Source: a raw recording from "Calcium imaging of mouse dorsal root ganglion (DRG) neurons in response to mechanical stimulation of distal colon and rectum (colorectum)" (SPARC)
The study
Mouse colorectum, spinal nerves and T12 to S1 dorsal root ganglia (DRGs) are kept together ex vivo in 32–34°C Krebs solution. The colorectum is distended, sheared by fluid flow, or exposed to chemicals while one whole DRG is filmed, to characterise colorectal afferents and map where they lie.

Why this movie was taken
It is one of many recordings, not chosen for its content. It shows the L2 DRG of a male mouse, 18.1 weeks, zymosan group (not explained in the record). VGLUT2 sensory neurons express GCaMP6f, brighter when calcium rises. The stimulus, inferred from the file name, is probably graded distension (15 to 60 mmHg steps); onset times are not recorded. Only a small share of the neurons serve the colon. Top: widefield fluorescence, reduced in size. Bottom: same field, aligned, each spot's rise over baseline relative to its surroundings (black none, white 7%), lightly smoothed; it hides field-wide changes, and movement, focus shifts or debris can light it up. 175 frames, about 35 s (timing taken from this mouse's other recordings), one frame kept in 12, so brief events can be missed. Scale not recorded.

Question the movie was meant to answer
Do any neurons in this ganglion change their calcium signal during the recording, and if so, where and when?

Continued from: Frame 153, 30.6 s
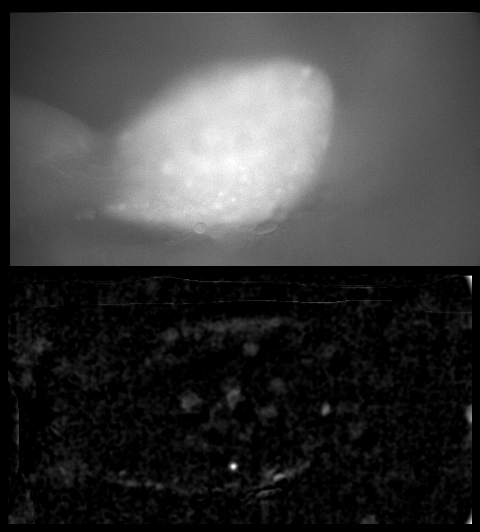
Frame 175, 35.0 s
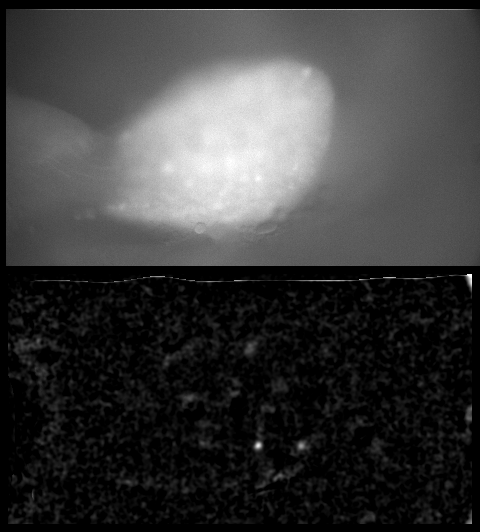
The neuron active since about 23 s finally stops or slows its firing, and at least one other neuron takes over. The long-active soma slips to about four fifths by 31.2 s, holds until 31.8 s, is about half by 32.6 s, faint by 33.6 s and nearly lost by 35.0 s. Calcium entry probably fell after about nine seconds, letting pumps and buffers clear the rest. A soma deeper in the ganglion, slightly raised from about 32 s, fires strongly between 33.0 and 33.8 s and stays bright, standing out in the raw fluorescence too. The movement pattern hardly changes meanwhile, so spiking is the best explanation. It lies about half a soma width from one of the two cells active at the start, so it is probably a close neighbour.

A second compact soma, toward the blunt end, rises steadily from about 34 s to the end. The tissue is still by then, so it too is probably firing. The blunt-margin spot fades away, remaining unproven, and the long-steady soma ends at less than half its starting contrast.

So several neurons did change calcium, mostly in the lower half and largely at different times. The last two rises came after the tissue had settled, so if the slides mark distension, neither began during a step.

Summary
VGLUT2 sensory neurons carry spikes from peripheral endings toward the cord; when spikes invade the soma, calcium enters and GCaMP6f brightens until pumps and buffers clear it. In L6 ganglia prepared this way, GCaMP6f resolved single spikes up to 4 Hz and merged into a raised level at 8 Hz (PMC6513768), so a plateau here probably means continued firing.

Activity passed among scattered somata. Two cells peaked near 1 s, a third at 4.2 s and a fourth at 6.2 s. The third fired again at 13.5 s, dipped without clearing, climbed from 17 s to a peak near 22 s, and lost most of its signal by 30 s. One of the first pair rose weakly again at 14.5–16 s. Another soma, weakly active from 16 to 21 s, fired strongly from 23 s until about 33 s. Finally one soma lit at 33–34 s and another, less surely, at 34–35 s. Broad patches and bands changed with tissue movement, so they are not evidence of firing.

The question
Yes, neurons changed calcium: at least six positions gave convincing responses and a seventh is probable, all in the lower half. Two are the first pair, closely followed by the third and fourth cells; the strong sustained cell and the late 33 s cell complete the six. The late cell lies about half a soma width from one of the first pair and is probably its neighbour.

Stimulus times are missing, but the tissue offers a probable clock. It slid four times, at about 6–11, 13.4–17.4, 19.3–24 and 25.7–30.5 s. Two other distension recordings of this ganglion show slides at nearly the same times; two shear-flow recordings show only jitter. In earlier work the protocol was four 5 s steps (PMC6513768), so the slides probably mark them. On that reading, no soma answered every step: the first four began before any step and the last two after all of them. Only the third cell's second burst started with a step. Firing unrelated to distension is therefore likely for several cells, and colonic input is unproven for all. Silent or out-of-focus cells cannot be told apart.

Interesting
1. Somata gave either bursts two to three seconds wide or rises lasting six to ten seconds, and one cell did both. The pattern is therefore not a fixed property of a cell. Splanchnic muscular afferents, whose somata lie in thoracolumbar ganglia, adapt faster to held distension than pelvic ones (PMC6288476), so the long rises need not be stretch responses. The durations are fairly sure, the cause a guess. Repeated timed distension with nerve recording would test this.

2. The third cell fell by nearly half as the third slide ended, and the strong cell began to fall as the fourth ended, after firing through the gap between them. This could be loss of stretch-evoked drive or chance, and the tissue jump exaggerates the first fall. The timing is fairly sure, the link speculative. Distension with the tissue held still, with and without blocking colonic nerve conduction, would test it.

3. The bright soma beside the strong cell, steady for the first 19 s, lost more than half its raw contrast by the end, mostly after 25 s, while other bright somata had recovered much of theirs when focus returned. It may have been firing tonically and then slowed; the rise map would hide a fall below baseline. I am fairly sure it dimmed, less sure why. Focal stacks and tetrodotoxin would separate silence from lost focus.

